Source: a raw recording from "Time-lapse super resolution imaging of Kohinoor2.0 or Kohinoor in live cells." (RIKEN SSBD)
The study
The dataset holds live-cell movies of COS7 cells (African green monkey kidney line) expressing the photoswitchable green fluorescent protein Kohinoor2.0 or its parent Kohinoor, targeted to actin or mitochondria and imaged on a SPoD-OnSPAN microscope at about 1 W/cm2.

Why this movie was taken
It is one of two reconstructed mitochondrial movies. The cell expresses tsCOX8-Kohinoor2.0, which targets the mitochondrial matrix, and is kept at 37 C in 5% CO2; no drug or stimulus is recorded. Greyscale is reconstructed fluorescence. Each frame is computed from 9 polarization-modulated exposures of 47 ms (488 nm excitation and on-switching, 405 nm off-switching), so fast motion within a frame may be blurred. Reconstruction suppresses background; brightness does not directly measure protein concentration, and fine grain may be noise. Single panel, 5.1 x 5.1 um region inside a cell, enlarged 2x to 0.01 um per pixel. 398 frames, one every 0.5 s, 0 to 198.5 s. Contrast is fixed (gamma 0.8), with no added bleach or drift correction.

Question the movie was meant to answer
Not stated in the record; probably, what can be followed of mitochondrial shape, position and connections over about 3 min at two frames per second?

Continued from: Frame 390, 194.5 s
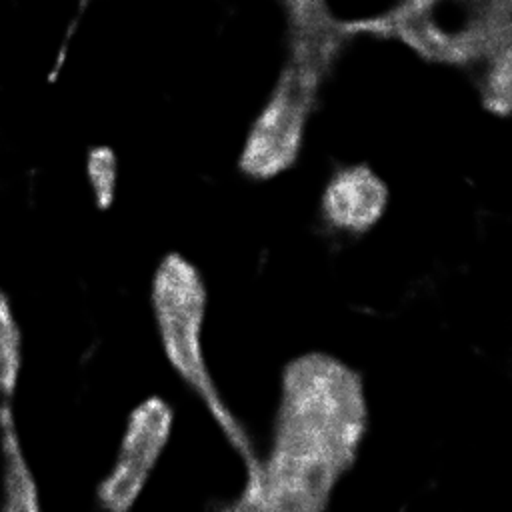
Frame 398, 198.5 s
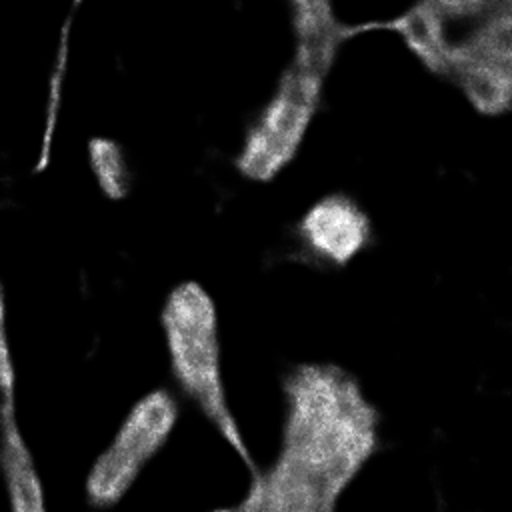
The network ends the movie still under tension, with one new tubule extending and older links strained but intact. The thread beside the small left-hand mitochondrion advances about 0.9 µm, fastest at first (near 0.3 µm/s) and almost stalled by 198.5 s, when its tip bends slightly. Motor pulling along a microtubule fits, and it passes its neighbour without contact.

The tadpole-shaped body is drawn about 0.3 µm toward the long tubule while its tail shortens and thins but stays attached. This supports pulling through the tail, without proving fusion. The arch–bridge junction remains a fine thread without breaking.

The lower-left rod, once the U's short arm, stretches out of the patch and narrows at its middle around 196.5–197 s, then recoils to a free rod with two rounded ends, so that waist did not lead to a cut; at 198.5 s its upper tip abuts the tadpole's flank. The isolated mitochondrion shifts about 0.35 µm, losing its rim pattern. A dim skirt and faint strand trail toward the tadpole's head, perhaps a thin matrix extension or out-of-focus membrane; no contact follows.

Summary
The matrix marker reveals a mitochondrial network that constantly trades connections while under tension. In mammalian cells generally, motors pull tubules along microtubules, mitofusins and OPA1 fuse them and Drp1 cuts them; none of these proteins is labelled here. Within 22 s the branched network sent out a matrix tubule about 2 µm long, at up to about 0.9 µm/s, which met a neighbour, and its loop opened. Two pieces left the lower-left arm by 35.5 s, while a thin tubule crossed from the left arm to the upper-right mitochondrion. The network had divided by 48 s, and the central junction came apart by 74.5 s. The left arm and left rod, in contact from 61.5 s, rounded into one compact body by 101 s, the best-supported fusion besides the arch–bridge junction, which formed at about 111 s and survived repeated thinning. From 127 s the body's fine tether docked, released and re-docked on the U-shaped mitochondrion, which lost its short arm by 160 s. The body parted from the arch by 182 s and ended as a tadpole. The rounded mitochondrion never merged for good, although dim necks held it to the bridge several times, for 9 s at 24–33 s and about 15 s at 128–143.5 s.

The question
The movie answers the presumed question partly. Shape and position are clear for as long as a mitochondrion stays in the patch: threads, bulbs, bending and motion of 0.3–0.9 µm/s remain resolved from 0 to 198.5 s, with some blur during fast motion (159–160 s). Connections are less certain. Clean gaps show separation, as between body and arch at 182 s, and lasting continuity supports fusion at the compact body (93–101 s) and arch–bridge junction (115–198.5 s). Many joins, however, cannot be told from docking or overlap, because the single matrix marker shows neither exchange between partners nor the outer membrane, and pieces leave the plane. The rod and short arm, for example, looked like one mass at 115 s, shared only a base at 132.5–145 s and parted by 148.5 s.

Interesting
First, the compact body's tether landed on the long tubule at 138.5 s, released by 150 s and returned to nearly the same place by 154.5 s. A shared microtubule or tethering site could guide it; in COS-7 cells such thin tubules are drawn out by KIF5B, mostly from ER contacts (PMC7478960). I am moderately confident of the return, but not of its cause. Imaging microtubules, ER and kinesin, with brief nocodazole treatment, would test this.

Second, narrowing predicted scission poorly: the arch–bridge waist thinned and recovered repeatedly, whereas the body–arch neck broke only after more than a minute. Tension may make reversible constrictions, with cutting needing another step. Confidence is fairly high for the reversals and low for the mechanism. Drp1 and outer-membrane labels, with Drp1 knockdown, would help.

Third, several mitochondria showed bright rims around dark centres, as in the small left-hand one at 129.5 s, and the compact body's pattern was reversible. Cristae rearrangement is possible, but rotation, grain or reconstruction could mimic it, so confidence is low. Simultaneous imaging of an inner-membrane dye, or correlative electron microscopy, would test it.

